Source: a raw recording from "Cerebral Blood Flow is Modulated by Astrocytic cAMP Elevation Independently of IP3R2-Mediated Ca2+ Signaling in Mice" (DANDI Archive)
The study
Astrocytes wrap the brain's blood vessels. The authors ask whether raising astrocyte cAMP changes vessel diameter, and whether this needs calcium release through IP3R2. bPAC, a bacterial enzyme that makes cAMP under blue light, is expressed in mouse cortical astrocytes by AAV.

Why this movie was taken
It is one of a set of recordings with blue-light pulses of different lengths (200 ms, 1 s, 3 s) in bPAC mice, with control mice for comparison; it was not chosen for what it shows. Female C57BL/6j bPAC mouse, 11 weeks, ketamine-xylazine anaesthesia; somatosensory cortex from above, one-photon macroscope. Left: fluorescence of Pink Flamindo in astrocytes (brighter when cAMP rises); vessels are dark, single cells not resolved. Right: smoothed brightness change from the first 18 s (mid-grey none, white brighter, black dimmer; ±23.1%). Blue light at 18.9-19.1 s; the even flash then is light leaking into the camera. The clip covers 0-119.2 s in 150 frames, about 0.8 s apart, each averaging 4 raw frames (5 Hz), from raw frames 231-830 of 1600. Scale not recorded. Blood volume, movement and bleaching also change brightness; motion and bleaching are not corrected.

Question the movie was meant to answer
Does the astrocyte cAMP signal change after a 200 ms blue-light pulse and, if so, when, where and for how long?

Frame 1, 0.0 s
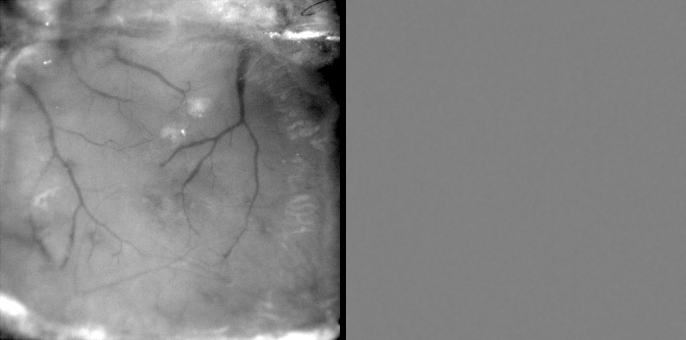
The cortical astrocytes are at rest, before the light pulse. Their fine processes fill the tissue between neurons and their endfeet wrap its vessels, so the diffuse glow is Pink Flamindo summed over many unresolved cells. The branching surface vessels look dark because blood carries no sensor and haemoglobin absorbs light.

Astrocytes normally make cAMP when transmitters such as noradrenaline or adenosine act on Gs-coupled receptors; phosphodiesterases break it down, and the balance sets the level that PKA and other effectors read. Here bPAC bypasses the receptors: blue light should make it convert ATP to cAMP inside the astrocytes. From other work, bPAC stays active for some seconds after light ends, so a 200 ms pulse could produce cAMP that builds up after the flash and declines as synthesis stops and breakdown catches up. The wider study asks whether such a rise changes vessel diameter, and whether IP3R2 calcium release is required.

The change map is nearly flat across the cortex, with no local patch of rising or falling sensor signal. That shows no departure from this recording's own baseline, not how much cAMP the cells contain. Ketamine-xylazine probably keeps noradrenergic drive low, since xylazine suppresses noradrenaline release.

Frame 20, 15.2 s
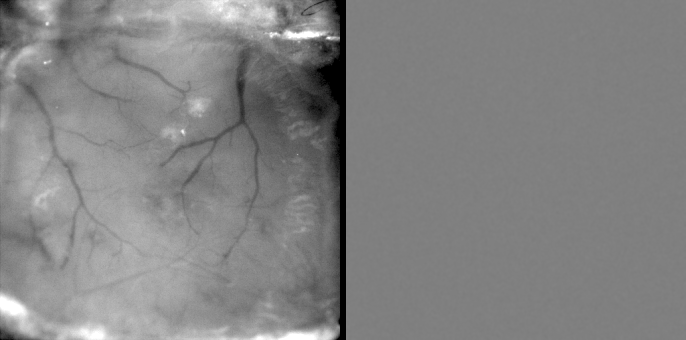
The astrocytes hold a steady resting state up to 15.2 s, with the light pulse still to come: Pink Flamindo signal neither rises nor falls anywhere in the cortex beyond frame-to-frame noise, and the surface vessels keep the same course and apparent width. Within what this view can detect, cAMP synthesis and phosphodiesterase breakdown are probably in balance. Brief rises in single cells or endfeet could be lost in the sum over many cells.

The steadiness also says something about bPAC. Its dark activity, and any activation by the light that excites the sensor, is either small or already offset by breakdown, because no progressive climb appears; a constant raised cAMP level would look the same. Bleaching and slow blood-volume drift are also too small to see over these 15 s, so a clear change that outlasts the flash would stand out against this baseline.

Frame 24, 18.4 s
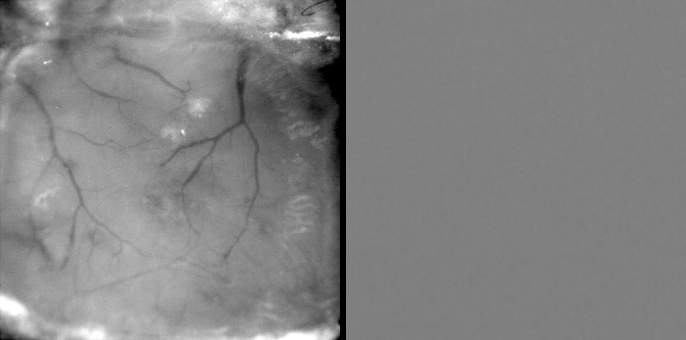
The astrocytes stay at rest through 18.4 s, just before the blue pulse. Pink Flamindo signal remains flat across the cortex and along the vessels, and the surface vessels show no visible widening or narrowing, so neither net cAMP nor blood volume has shifted enough to detect here.

This is the last resting state before bPAC is driven. The map is scaled to ±23.1%, so drifts of a percent or so could still pass unseen, but no slow ramp or spreading wave is under way that could later be mistaken for a response. The flash itself will report only leaked light. Evidence for cAMP made by bPAC would have to be a brightening that persists or grows once the light is off.

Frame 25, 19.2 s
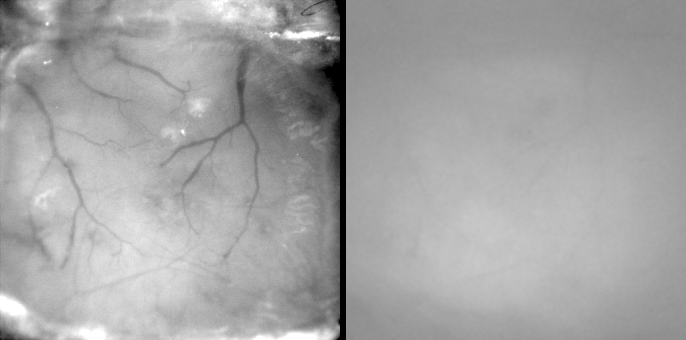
The astrocytes have just received the blue pulse, which should be switching on bPAC. Blue light absorbed by its flavin-bound BLUF domain activates the attached cyclase, so cAMP synthesis from ATP probably starts within this interval. The abrupt brightening, about 12% in the brightest lower-central cortex, mixes leaked light with whatever the sensor already reports. In one control mouse, an interval lit throughout by a longer pulse brightened by only about 10%, so 200 ms of light here should add roughly a quarter of that; most of the rise in the core is therefore probably an early Pink Flamindo response, if the light was similar.

The brightening is strongest over the central and lower cortex and weaker toward the edges. The leak in the control mouse has much the same gradient, so the pattern alone cannot separate light from sensor, but it does suggest that bPAC drive is uneven. Some vessels stand out faintly as smaller increases, as expected where there is no sensor and haemoglobin absorbs light; this is not evidence of less cAMP around them. The surface vessels keep their apparent width, so no vascular response is visible.

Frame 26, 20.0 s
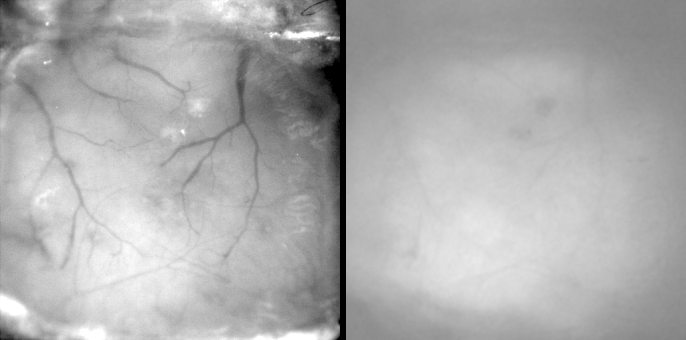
The astrocytes are probably now accumulating cAMP. The blue light is off, yet the Pink Flamindo signal has climbed further, to about 17-18% above baseline in the lower-central cortex and about 13% in the central cortex, so leaked light cannot explain it. bPAC, still active after the pulse, is probably making cAMP faster than phosphodiesterases remove it. The rise appears across the field at once, strongest in the lower-central cortex and weak at the margins, as expected for parallel activation of many cells rather than a spreading wave; uneven light or expression could set the gradient.

Pink Flamindo is built from mApple, and blue light can photoactivate some mApple-based sensors, so a direct effect of light has to be considered. In cultured cells carrying Pink Flamindo without bPAC, blue light caused little increase (PMC5544736), which makes such an effect less likely here. Surface vessels show no clear narrowing, making blood loss from the tissue an unlikely main cause; they gain less because they hold no sensor.

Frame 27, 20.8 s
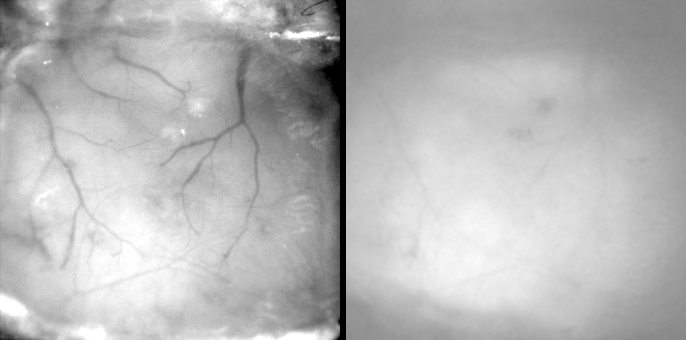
The astrocytes are still gaining cAMP more than a second after the light went off. Pink Flamindo signal climbs by about three percentage points, to roughly 20-21% above baseline in the lower-central cortex, 16% in the central cortex and 12% in the upper cortex, and less toward the margins. Lit bPAC is probably still outpacing the phosphodiesterases; slow cAMP binding by the sensor could add to the lag.

This interval and the last lie wholly after the pulse, so the further climb is not an averaging effect. A direct light effect on sensor or tissue is also unlikely: one control mouse, given a pulse five times longer, was already back at its baseline at this time, with no lasting brightening.

The bright region gains in place without an advancing front, consistent with each cell making its own cAMP. Surface vessels stand out more as the tissue around them brightens, but their width shows no clear change, so any vascular effect is not yet visible.

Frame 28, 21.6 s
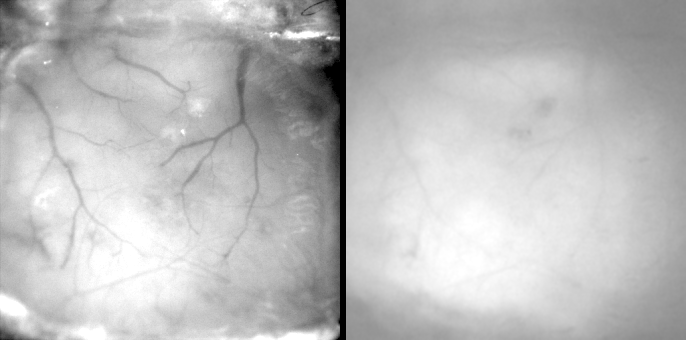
The astrocytes are still accumulating cAMP about 2.5 s after the pulse, but the gain is slowing. Pink Flamindo signal rises by only about one and a half percentage points, half the gain of the previous interval, to roughly 21-22% in the lower-central cortex, 17% in the central cortex and 13% in the upper cortex, while the margins stay far lower. Less bright tissue that is well below the map's limit slows in the same way, so this is not just clipping of the brightest patches. Slowing is what falling bPAC activity, with phosphodiesterases working on a larger cAMP pool, would produce; gradual filling of the sensor's binding sites could add to it.

The gain is again in place, and the less bright tissue between patches rises too, so there is still no sign of a wave passing between cells. Several surface branches stand out more in the change map, probably because sensor-filled tissue brightens around vessels that contain none. Added blood absorption could contribute, but the vessels themselves show no clear change in width.

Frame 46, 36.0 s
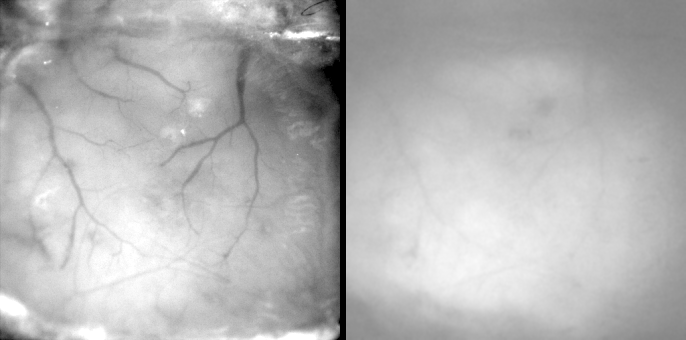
The astrocytes have passed their cAMP peak and are now losing cAMP, at rates that differ between regions. Pink Flamindo signal gains a little more, stays almost level from about 22 to 29 s with a maximum near 25-26 s, some 6-7 s after the pulse, then sinks. By 36.0 s the brightest lower-central tissue is at roughly 20% and has lost only about a tenth of its rise, whereas the central cortex has lost nearly a fifth and the upper cortex about 30%, falling from 14% to 10%. Clipping at the map limit blurs the exact peak only in the brightest patch.

As bPAC relaxes in the dark, phosphodiesterases are probably overtaking synthesis, first where the peak was lower. The sensor was not completely full, because a 1 s pulse in the same mouse drove the same core to about 29%. That is little more signal for five times the light, though, so a partly filled sensor may flatten the core's early decline. Bleaching is an unlikely main cause given the flat baseline and a control mouse that loses well under 1% by this time. The signal fades in place, again without a travelling front, and surface vessels show no clear width change.

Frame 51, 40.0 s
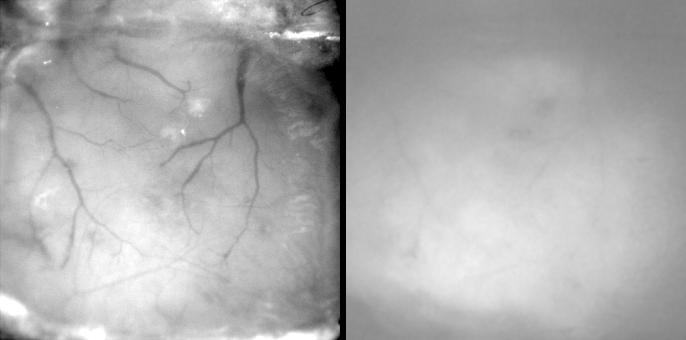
The astrocytes keep losing cAMP, slowly, and about 21 s after the pulse most of the rise is still there. Pink Flamindo signal falls by only another one to two percentage points over these 4 s, leaving the brightest lower-central tissue roughly 18-19% above baseline. The rise took a few seconds, so clearance is much slower than build-up. Residual bPAC activity probably still offsets part of the phosphodiesterase breakdown, and slow cAMP unbinding from the sensor could stretch the fall.

The decline is more obvious in the upper and left cortex, which was less bright to begin with, than in the brightest core. Weaker bPAC drive there may leave less synthesis opposing breakdown, or a partly filled sensor may hide cAMP loss in the core; uneven blood absorption could also contribute. The cortex dims in place, without a moving front, and the surface vessels show no clear width change, though smaller changes could escape this view.

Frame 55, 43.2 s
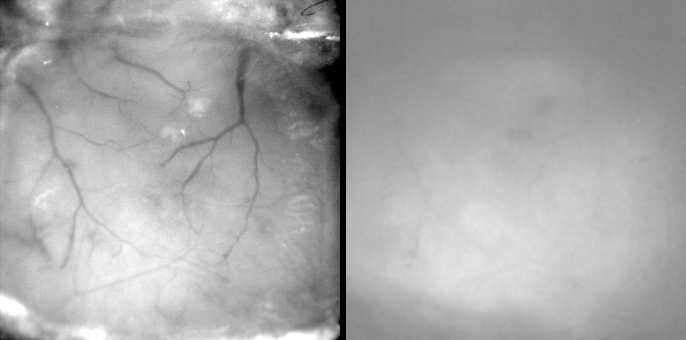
The astrocytes continue to lose cAMP, a little faster than before, and about 24 s after the pulse most of the rise in the core still remains. Pink Flamindo signal sinks by nearly two percentage points in the brightest lower-central tissue, to about 17% above baseline, and by a similar amount in the left and upper cortex. The same loss takes a far larger share of the smaller signal in the upper cortex, which has fallen to about 6%, less than half its peak. The decline has no sudden drop or rebound, so phosphodiesterases are probably working through the pool while synthesis fades.

In neurons, cAMP-gated currents evoked by a brief flash on bPAC peaked within about a second and halved in about 10 s (PMC8522238), which includes both bPAC's own shut-off and cAMP clearance. The astrocyte core here keeps about three quarters of its signal after 24 s, so residual synthesis should be weakening; limited phosphodiesterase capacity or a nearly filled sensor become more likely contributors to the slow start.

Surface vessels show no clear width change, but increased blood in unresolved vessels could still contribute to the dimming.

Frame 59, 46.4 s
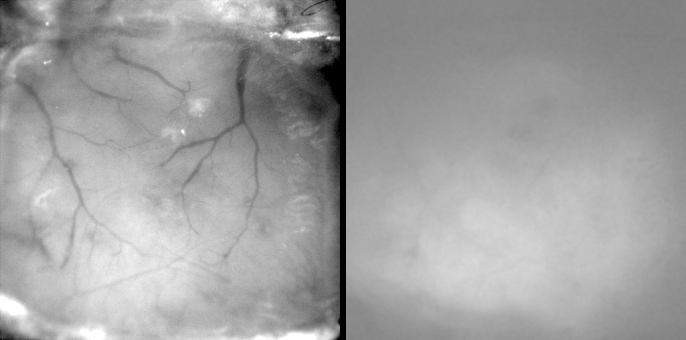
The astrocytes keep losing cAMP, and the loss now reaches the core fully. About 27 s after the pulse, Pink Flamindo signal in the brightest lower-central tissue has dropped by roughly two and a half percentage points in 3.2 s, to about 14-15% above baseline, clearly faster than before. The left and upper cortex fall by slightly less in absolute terms, about two percentage points, leaving the upper cortex only about 4% above rest.

A core that catches up is what fading bPAC synthesis would produce, since phosphodiesterase breakdown is then less opposed; a sensor moving out of its near-filled range would look similar. Sustained strong synthesis at this stage becomes less likely, though one small change in slope cannot separate these causes.

The cortex dims in place, with no moving front. Surface vessels show no clear width change, and their marks in the change map soften as the surrounding tissue dims, which fits falling sensor signal, although more blood in unresolved vessels could still contribute.

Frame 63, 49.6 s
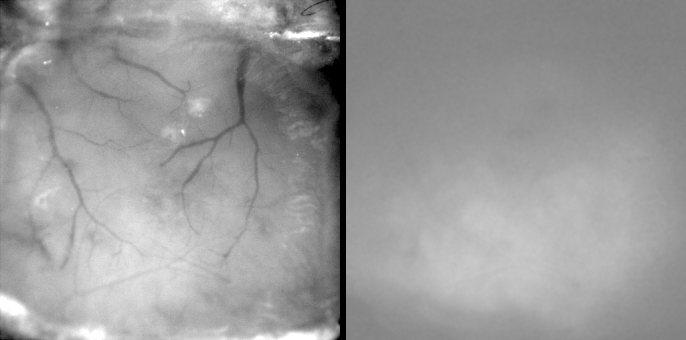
The astrocytes are now clearing cAMP steadily across the cortex, and about 30 s after the pulse the core has lost nearly half of its rise. Pink Flamindo signal in the brightest lower-central tissue drops by another two percentage points or so, to roughly 12-13% above baseline, while parts of the upper cortex are within a few percent of rest.

The core's loss has not slowed as its signal shrinks; since 36 s it has, if anything, quickened. Breakdown proportional to cAMP alone would slow as the pool empties, so an additional process probably shaped the early decline: residual bPAC synthesis that has since faded, a nearly filled sensor that hid early losses, or phosphodiesterases working near capacity. Slow cAMP unbinding alone now looks less likely.

Gradually increasing blood absorption could also steepen the fall, but the surface vessels show no clear widening. The dimming remains smooth and in place, without a moving front.

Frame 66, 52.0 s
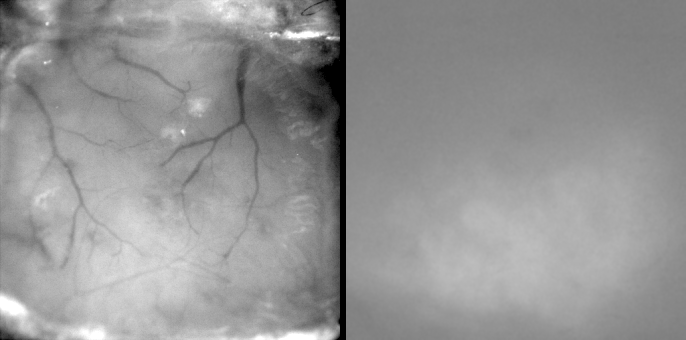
The astrocytes keep clearing cAMP, and about 33 s after the pulse those in the upper cortex are almost back to rest while the lower cortex still holds a reduced rise. Pink Flamindo signal in the core falls by roughly two more percentage points in 2.4 s, to about 9-10% above baseline, and the upper cortex now lies within a percent or two of its starting level. The core's loss still has not slowed.

The strongest remaining signal is no longer in the tissue that rose most: it has moved toward the lower-right side of the core, because the original brightest patch has been losing signal faster. Size of rise alone does not set clearance. The left cortex and the lower-right cortex peaked at similar levels, about 17% and 16%, yet the left now keeps about 4% and the lower right nearly 8%. The same map of early and late tissue appears in this mouse after a 1 s pulse, so it is a stable local property, perhaps phosphodiesterase activity, bPAC level or the depth of light, rather than chance. The bright area shrinks because regions finish in turn, not because a wave crosses the cortex.

No undershoot is evident yet, and the surface vessels show no clear width change.

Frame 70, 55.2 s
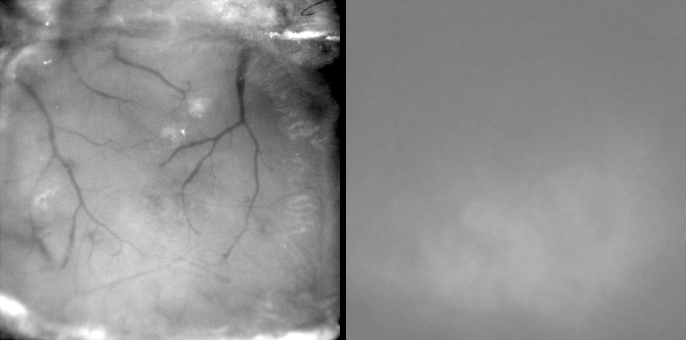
The astrocytes in the core are still clearing cAMP, while those in the upper cortex have almost finished. About 36 s after the pulse, Pink Flamindo signal in the lower-central tissue has fallen by roughly another two percentage points, to about 7-8% above baseline, or around a third of its peak. That took 3.2 s rather than 2.4 s, so the loss may be starting to slow, as it would if phosphodiesterases were now emptying a shrinking pool with little bPAC synthesis left; the difference is too small to be sure.

The upper cortex stays close to its starting level without a clear undershoot, which favours completed clearance over a large blood-volume or bleaching effect.

The remaining signal is patchy, and the same patches persist as they dim. Local differences in bPAC or sensor expression, or in overlying vessels, could produce this; no wave crosses between them. Surface vessels show no clear width change.

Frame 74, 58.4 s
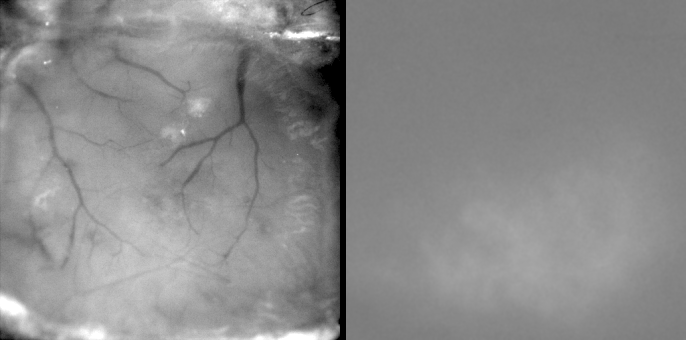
The astrocytes in the core are nearing the end of cAMP clearance, about 39 s after the pulse. Pink Flamindo signal in the lower-central tissue loses a little over two percentage points, leaving about 5% above baseline, or a little under a quarter of its peak. That is the same absolute loss as over the previous 3.2 s, although slower than around 50 s. Because less signal remains, the same loss is a larger share of it, roughly 30% against about a quarter before. The phosphodiesterases are therefore not simply slowing in step with a shrinking pool, although bleaching or blood-volume drift now weighs more against so small a signal.

The upper cortex drifts down very slightly and lies at its starting level, still without a clear undershoot. The patches in the lower cortex fade smoothly in place, so each region probably clears its own cAMP rather than passing it on. Surface vessels keep their apparent width, so no vascular response is resolved here.

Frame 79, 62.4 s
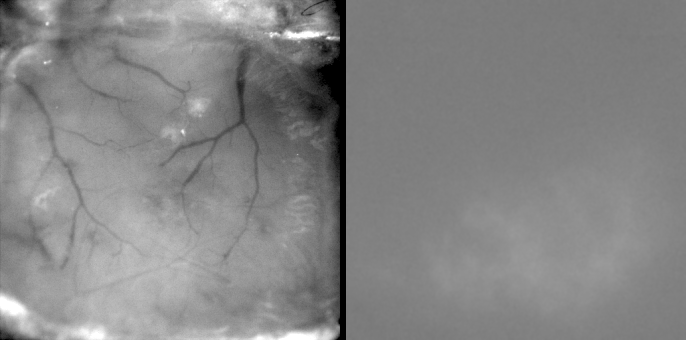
The astrocytes in the core have cleared most of their extra cAMP about 43 s after the pulse. Pink Flamindo signal in the lower-central tissue falls by another 2.3 percentage points over 4 s, to about 2-3% above baseline, with about 4% left in the last bright patches.

The fraction of remaining signal lost is growing: roughly a quarter, then 30%, then 40% or more over successive intervals of 3-4 s. Breakdown strictly proportional to cAMP would lose a constant fraction, so the fall is steeper than a single exponential, even when slow drift of the baseline is allowed for. Phosphodiesterases working near capacity, bPAC synthesis that is only now ending, or the summing of cells that finish at different times could produce this. Cooperative cAMP binding is an unlikely explanation, since Pink Flamindo has a Hill coefficient near 1 (PMC5544736).

The upper cortex stays within about a percent of its starting level, with no clear undershoot. The faint patches dim in place without a travelling front, and surface vessels show no clear width change.

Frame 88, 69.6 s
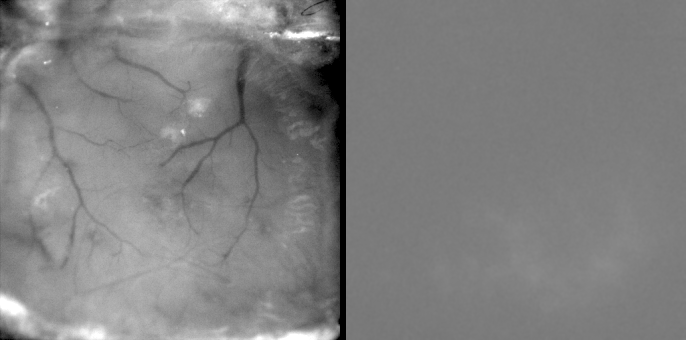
The astrocytes in the lower cortex have now cleared nearly all of their extra cAMP, about 50 s after the pulse. Over these 7 s, Pink Flamindo signal in the former core falls from 2-3% to its starting level, with no step or rebound, and only a few patches keep about 1.5% above baseline. Losing that much in 7 s is again faster than a constant fraction would give, which continues to argue against simple proportional breakdown, though drift makes the tail uncertain.

The last faint signal lies to the lower right, not in the tissue that brightened most: its strongest patch peaked at only about 16%, against 23% in the original core, which has already reached rest. These cells probably finish late because local breakdown is slower or synthesis lasts longer there, not because they made the most cAMP.

The upper cortex sits almost a percent below its starting level. A control mouse without a response drifts down by about the same amount by this time, so bleaching or slow blood-volume drift is a sufficient explanation. Surface vessels show no clear width change.

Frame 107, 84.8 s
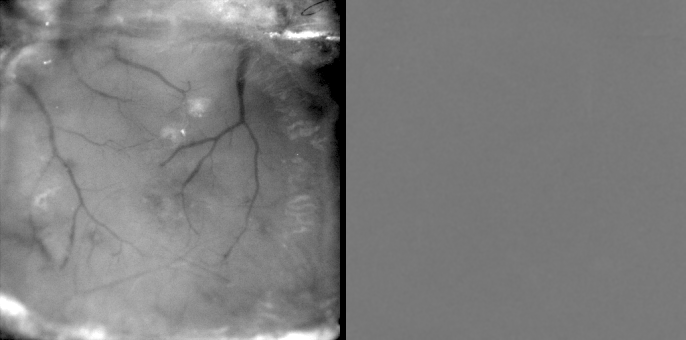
The astrocytes have now cleared essentially all of the extra cAMP that can be detected here, about 66 s after the pulse. The last Pink Flamindo patches, in the lower and lower-right cortex, fade gradually in place, are barely visible by 80-82 s, and have merged into a nearly uniform cortex by 84.8 s. The visible response to a single 200 ms pulse therefore lasts about a minute, with a rise of seconds and a much longer clearance. Full reversal makes permanent photoconversion of the sensor an unlikely main cause, and suggests that phosphodiesterases have caught up with whatever bPAC synthesis remained.

The whole cortex, including the early-clearing upper part, now lies about 1.3% below its starting level. A control mouse that never responded shows nearly the same loss at this time, so bleaching or slow blood-volume drift is much more likely than cAMP below rest; the same drift could hide a small residual rise. Surface vessels show no clear width change.

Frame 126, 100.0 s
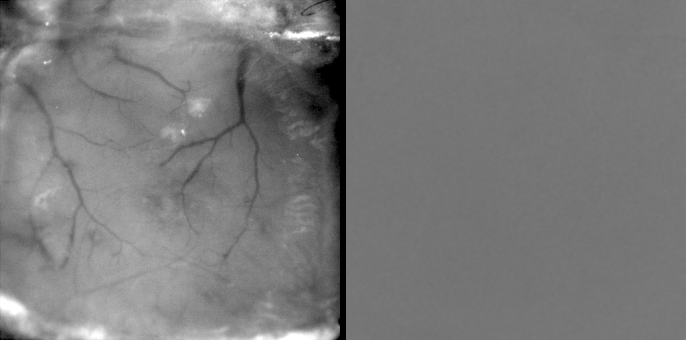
The astrocytes have settled back to a steady state, and no further cAMP response appears up to 100.0 s, about 81 s after the pulse. Pink Flamindo signal stays uniform across the cortex, with no second rise, oscillation or lingering patch in the formerly brightest core. bPAC synthesis is therefore probably negligible, with resting synthesis and phosphodiesterase breakdown in balance again. PKA targets phosphorylated during the transient could stay modified for longer, but this sensor would not show it.

The whole cortex remains about one to two percent below its starting level, perhaps drifting down by a fraction of a percent. Bleaching too slow to notice during the 15 s baseline could add up to this over 80 s, so the offset need not mean cAMP below rest, though a small blood-volume increase could contribute. Surface vessels keep their apparent width, so no delayed vascular response is resolved.

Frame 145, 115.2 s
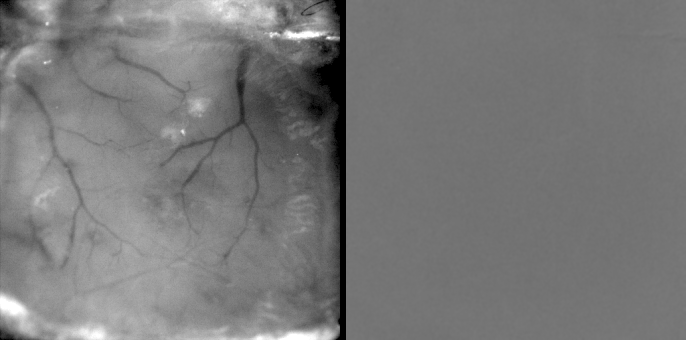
The astrocytes stay at their post-response steady state through 115.2 s, about 96 s after the pulse. Pink Flamindo signal shows no second rise, local patch or wave, so a single 200 ms pulse gave one transient lasting about a minute, and nothing here suggests delayed or self-renewing cAMP synthesis.

The whole cortex dims slightly further, by about half a percent since 100 s, to a little over two percent below its starting level. The loss is nearly even, slightly greater over the exposed cortex than at the margins, and a control mouse that never responded has lost almost as much. Slow sensor bleaching is therefore a likelier cause than cAMP falling below rest, although a gradual blood-volume change common to both mice could add to it. Very faint vessel lines in the change map appear slightly less dimmed than the tissue beside them, as fading sensor around sensor-free vessels would produce; the cortex has hardly moved, so displacement is a weaker explanation. The surface vessels keep their apparent width, so no late vascular response is resolved; smaller diameter changes remain untested in this view.

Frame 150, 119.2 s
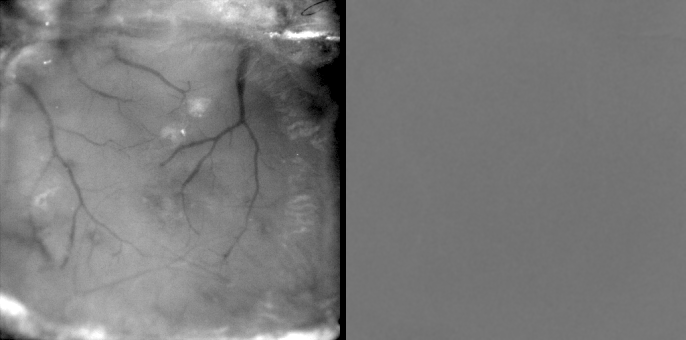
The astrocytes remain at their post-response steady state to the end of the clip, about 100 s after the pulse. Pink Flamindo signal is nearly even across the cortex and holds about two percent below its starting level, with no renewed rise, local patch or further dimming beyond frame-to-frame noise. The faint vessel lines persist at the same strength, which fits slow fading of the sensor around vessels that contain none.

In this recording, then, one 200 ms pulse was followed by a single reversible rise, strongest in the lower-central cortex, that peaked about 6-7 s after the pulse and cleared over roughly a minute, last in the lower-right cortex rather than where it had been brightest. Brief bPAC synthesis followed by slower phosphodiesterase breakdown is the likeliest cause. A control mouse given a longer pulse brightened only while the light was on, which makes a direct effect of light on sensor or tissue unlikely. Surface vessels show no clear width change, which leaves smaller diameter changes and the role of IP3R2 untested here.

